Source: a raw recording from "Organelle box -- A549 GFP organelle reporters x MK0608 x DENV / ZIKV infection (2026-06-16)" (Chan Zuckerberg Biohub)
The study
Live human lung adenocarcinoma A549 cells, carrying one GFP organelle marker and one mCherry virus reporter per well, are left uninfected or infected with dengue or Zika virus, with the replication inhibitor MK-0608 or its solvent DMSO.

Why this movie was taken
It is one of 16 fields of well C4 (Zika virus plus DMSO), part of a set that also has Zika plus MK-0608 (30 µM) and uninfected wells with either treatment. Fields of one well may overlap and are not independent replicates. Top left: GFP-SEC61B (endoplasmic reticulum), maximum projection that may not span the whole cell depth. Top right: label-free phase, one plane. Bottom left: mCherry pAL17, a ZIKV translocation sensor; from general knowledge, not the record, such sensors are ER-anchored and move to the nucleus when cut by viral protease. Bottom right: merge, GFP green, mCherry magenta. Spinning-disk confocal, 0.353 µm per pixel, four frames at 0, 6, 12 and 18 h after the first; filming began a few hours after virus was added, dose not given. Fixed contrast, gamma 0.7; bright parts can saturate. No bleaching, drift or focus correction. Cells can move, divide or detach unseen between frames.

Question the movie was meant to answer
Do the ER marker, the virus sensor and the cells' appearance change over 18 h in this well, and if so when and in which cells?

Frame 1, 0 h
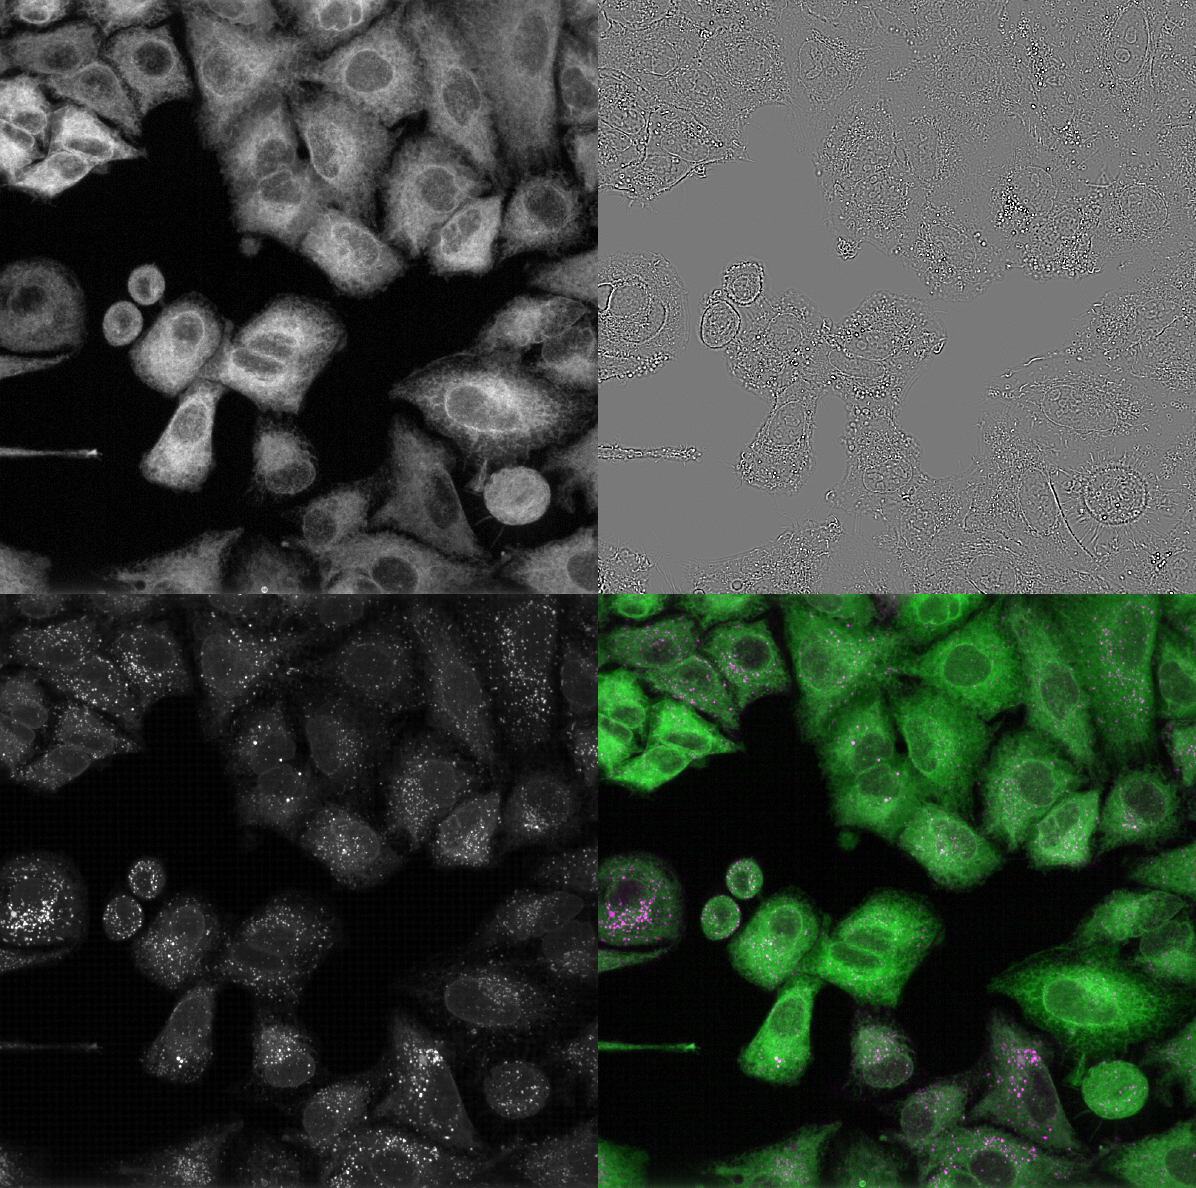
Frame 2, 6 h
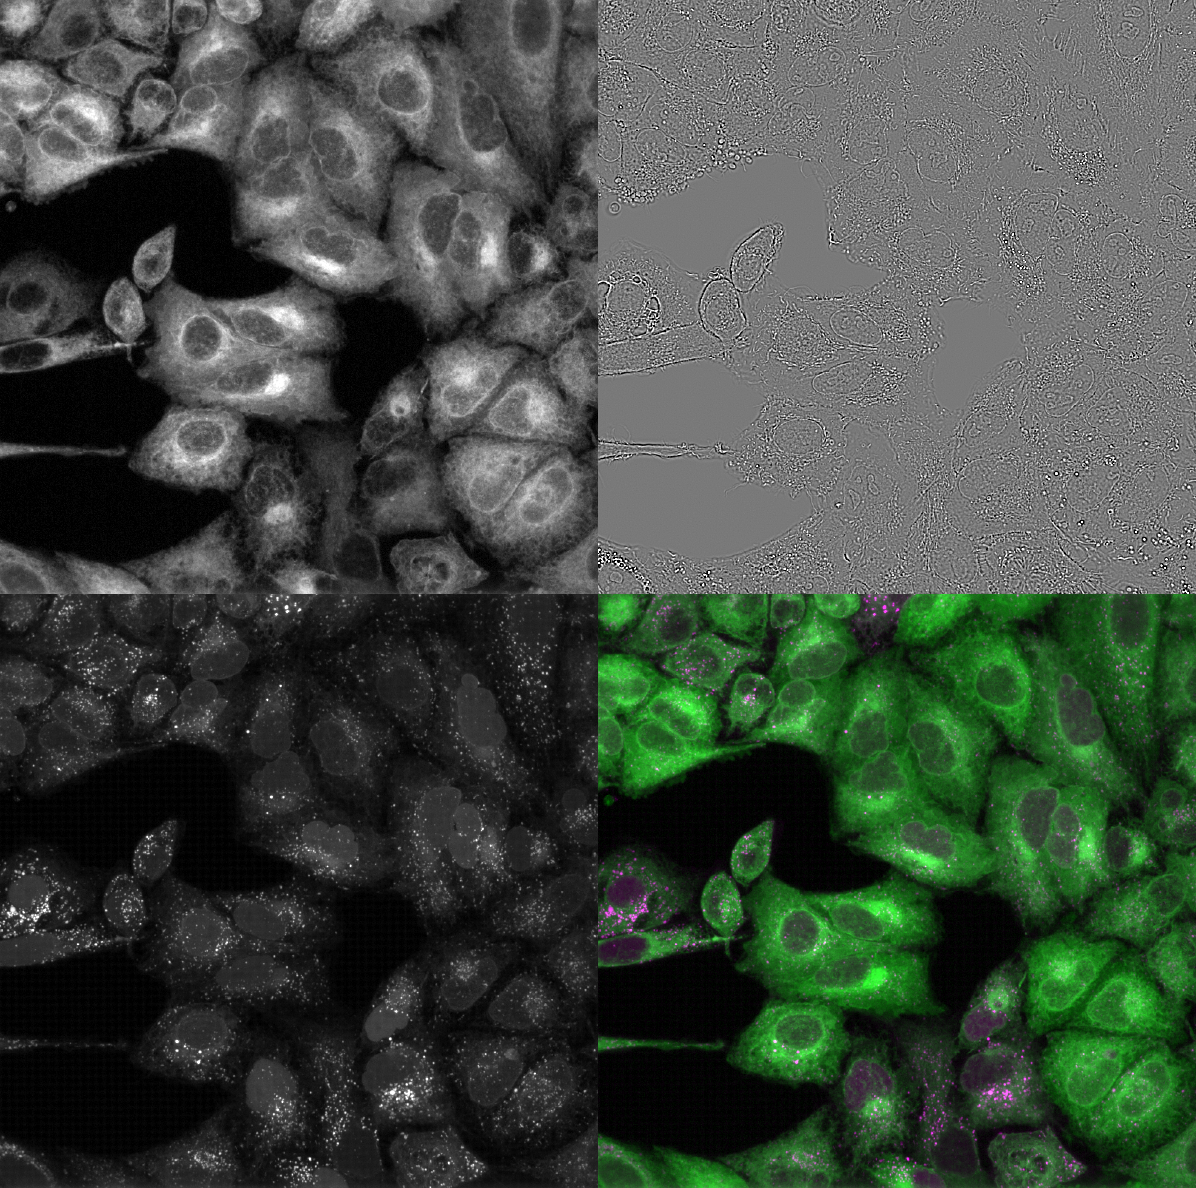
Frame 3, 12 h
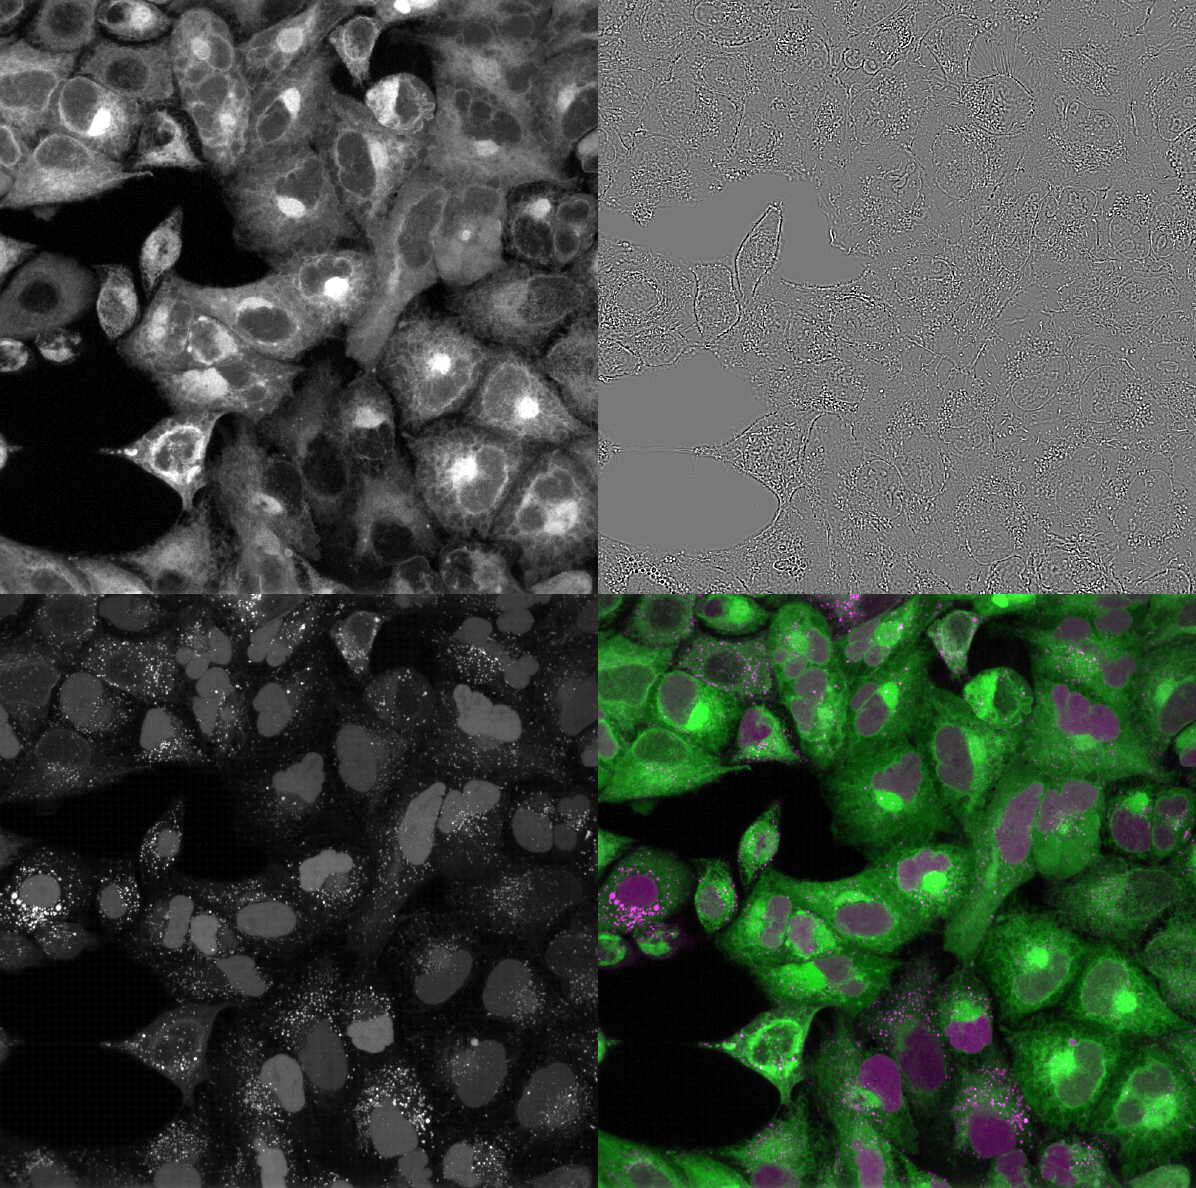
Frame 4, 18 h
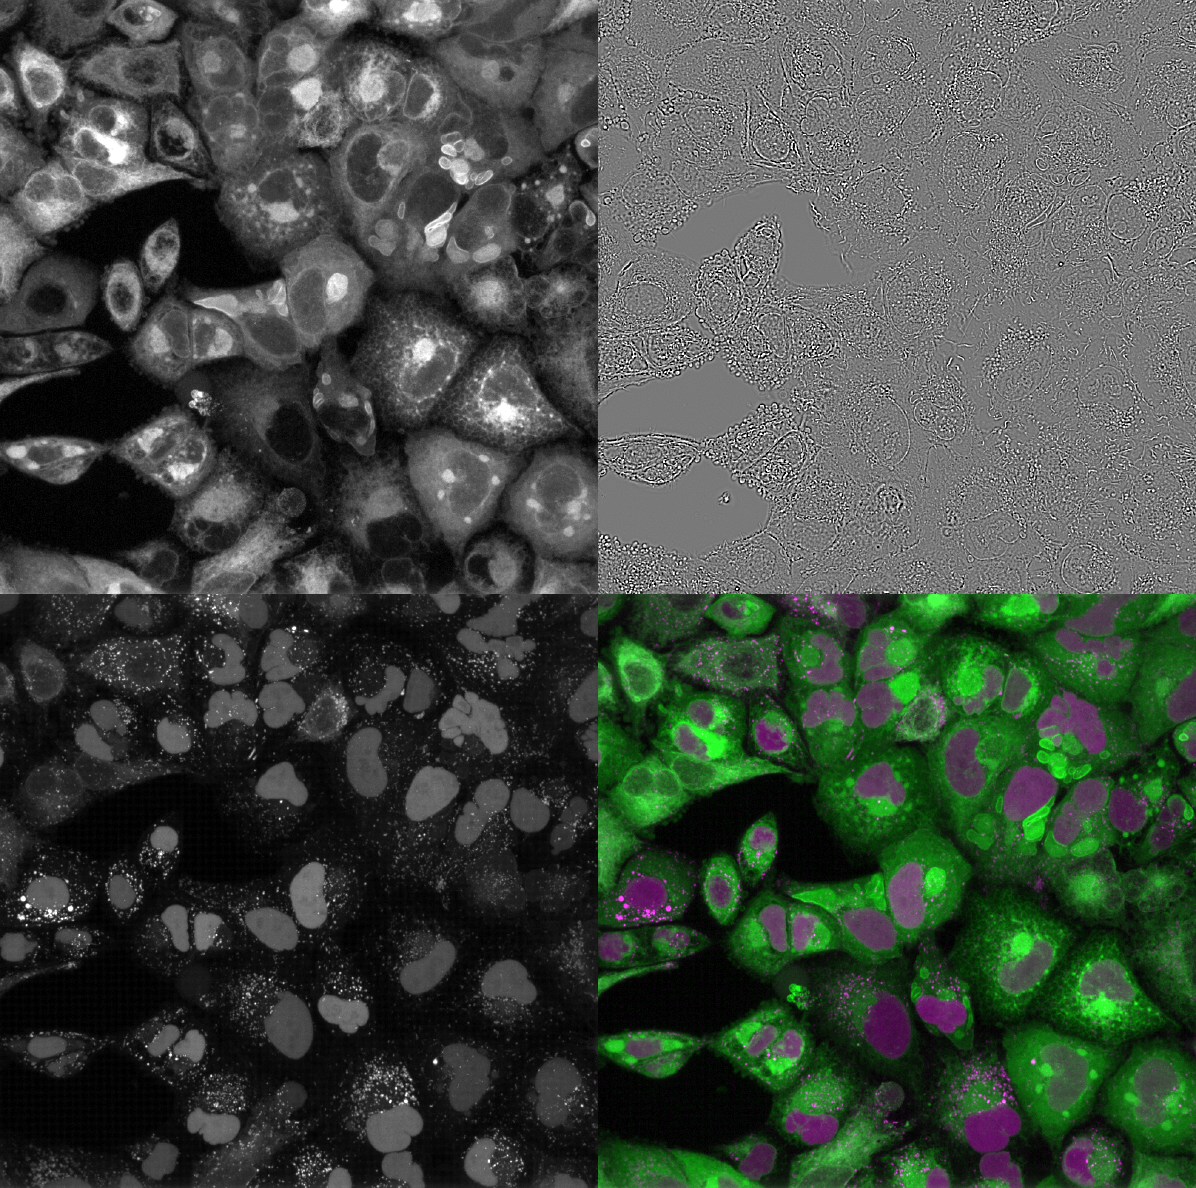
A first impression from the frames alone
Compact ER gives way to sharp-edged, partly hollow SEC61B plates and rimmed ovals. At 18 h several sensor-positive cells carry clustered ovals whose rims are brighter than their centres. Others carry flat-sided slabs, including a long slab and folded stack in the trio's upper cell, which held a rounded mass at 12 h. From established knowledge, organised smooth ER, stress whorls and swollen cisternae can look like this. My inference is a second stage of ER remodelling, in which gathered membrane is stacked or zippered or its lumen swells. The hollow ovals and solid slabs may be two different structures. GFP-SEC61B overexpression could contribute, but the uninfected fields compared kept spread networks.

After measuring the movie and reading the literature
Zika-infected cells form sharp-edged ER bodies late
By the last frame, 18 hours into filming, three of three fields of one Zika-infected well contain sharply outlined oval or slab-like bodies bright with an endoplasmic reticulum marker; what they are is untested, and two of the hollowest-looking ovals measured are lobes or fragments of the nucleus.

What the bodies are was not testable here: there is no DNA stain, luminal ER marker, z stack, electron microscopy or stress readout, and frames are six hours apart. What follows separates what is seen from that.

Seen. By 18 h, cells in this Zika-infected field hold sharply outlined SEC61B ovals, a slab with parallel bright lines and a tapered plate, not seen in the first two frames. Several outlines match edges in the label-free phase panel and measured values are unsaturated, so display scaling is unlikely to have made them. Maximum projection can stack separate membranes and brighten a hollow body's centre, so rim and centre values cannot prove a solid interior.

The first reader's picture needs correcting. Of 14 bodies measured, two of the hollowest hold sensor at nuclear level (0.30; nearby nuclei 0.21-0.28; cytoplasm 0.026): they are nuclear lobes or micronuclei. The other 12 of 12 are brighter inside than around; only 5 of 12 have rims over 1.3 times the centre. Conversion of the earlier mass is unproven: one cell seems to keep its mass beside new ovals, another shows a slab where a mass is no longer seen.

Sharp-edged, sensor-negative bodies at 18 h numbered 51, 33 and 43 in three Zika+DMSO fields, 3 in one Zika+MK-0608 field, and 1 and 0 in two uninfected fields. These counts include matte masses. Against a large rimmed class, only 5 of 34, 1 of 23 and 1 of 27 passed a stricter rim test, which missed visible ovals and was not run on controls; and a link between rims and low sensor held in one of three fields. All three vehicle fields come from one well. In the drug-treated field many nuclei carry sensor but bodies are few, so sensor cleavage alone does not predict them.

Inferred. Stacked or whorled ER is the best single identity, about 0.45. The nearest paper opened, PMC8026990, shows GFP-Sec61beta-labelled oval ER rings up to 5-10 µm under drug stress, not increased by SEC61B overexpression. Cause is untested; reported Zika effects on SERCA (PMC12282174) do not match thapsigargin in direction. Micronuclei that burst and filled with ER remain a serious rival for small ovals, and replication-type ER masses (PMC10754076) explain many counted bodies.

Left as new, if confirmed, is the appearance of such bodies in live Zika-infected cells. Whorls are a familiar stress structure, so I score this a new case of a known kind.

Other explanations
1. Nuclear lobes or micronuclei: SHOWN for 2 of 14 measured bodies; sensor-positive micronucleus-like bodies also lie near ovals in C4_2. Not the sensor-negative bodies or slabs.
2. Ruptured micronuclei that lost the sensor and filled with ER: fits small ovals beside sensor-positive ones; against it, flat 10-17 µm slabs. No DNA stain, so not excluded; about 0.2 for a substantial share of the ovals.
3. Swollen cisternae or paraptosis-like vacuoles: predicts dark interiors; measured interiors are bright, but a maximum projection overlays top and bottom membranes, and 5 of 12 have rims over 1.3x. About 0.15.
4. Ordinary compact viral replication ER (main replication compartment/convoluted membranes): explains matte masses from 6-12 h, most of the detector count, and may give rise to the sharp bodies. About 0.15 as full explanation.
5. GFP-SEC61B overexpression alone: 0 of 2 uninfected fields with the same marker show clusters or slabs, so not sufficient; a contribution is untested.
6. Dying-cell debris or engulfed cells: some bodies lie by blebbing cells in C4_2; main examples are in spread cells. About 0.05.
7. Saturation, focus or display artefact: unlikely, given phase outlines and unsaturated values.

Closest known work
NEAREST: PMC8026990 (passages read): ER whorls under thapsigargin, GFP-Sec61beta-labelled oval rings up to 5-10 µm; similar appearance and same marker, but drug stress in NRK cells; passages read do not describe flavivirus infection. Left as new: such bodies in live Zika-infected cells, if they are whorls.
PMC10754076 (passages read): live super-resolution of ZIKV-infected HeLa, ER clusters merging into perinuclear main replication compartments by about 28-32 hpi; matches the matte masses; no sharp-edged ovals or slabs in passages read.
PMC7708840 (passages read): ZIKV-infected U87 with Sec61beta-GFP, fixed STED, crescent-shaped dense tubular matrix; same marker and virus, different shape.
PMC6971992 (review, passages read): convoluted membranes, zippered ER only in ZIKV-infected Huh7, ER-derived vacuoles with paraptosis-like death (citing Monel 2017, not opened).
PMC9640912 (passages read): ER-anchored reporter in live DENV-infected U2OS; ER intensity rises with nuclear translocation.
PMC8435300 (passages read): EM tomography; pod-like, deranged ER, no micrometre slabs in passages read.
PMC12282174 (passages read): ZIKV NS2A-SERCA2 and ER stress; but SERCA2 is raised, knocking it down reduced stress, and SERCA inhibitors impede infection, so it is not equivalent to thapsigargin.
PMC8080619 (opened; passages do not cover ER filling) and PMC3206950 (abstract only): micronuclei.

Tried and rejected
Plain gradient/ridge threshold returned no output and was replaced by the closed-contour detector. A field-level mCherry area threshold did not separate infected from uninfected fields (18 h: 0.22, 0.23, 0.29 in Zika; 0.25 in Zika+MK; 0.14 and 0.27 uninfected), because sensor-bright cytoplasm passes too; images show filled nuclei in the infected D4_12 field and not in the uninfected ones. The idea that rimmed bodies are sensor-poorer than matte masses held in 1 of 3 fields and was dropped. The strict rim test was not run on controls, and counts were not normalised to cell number.

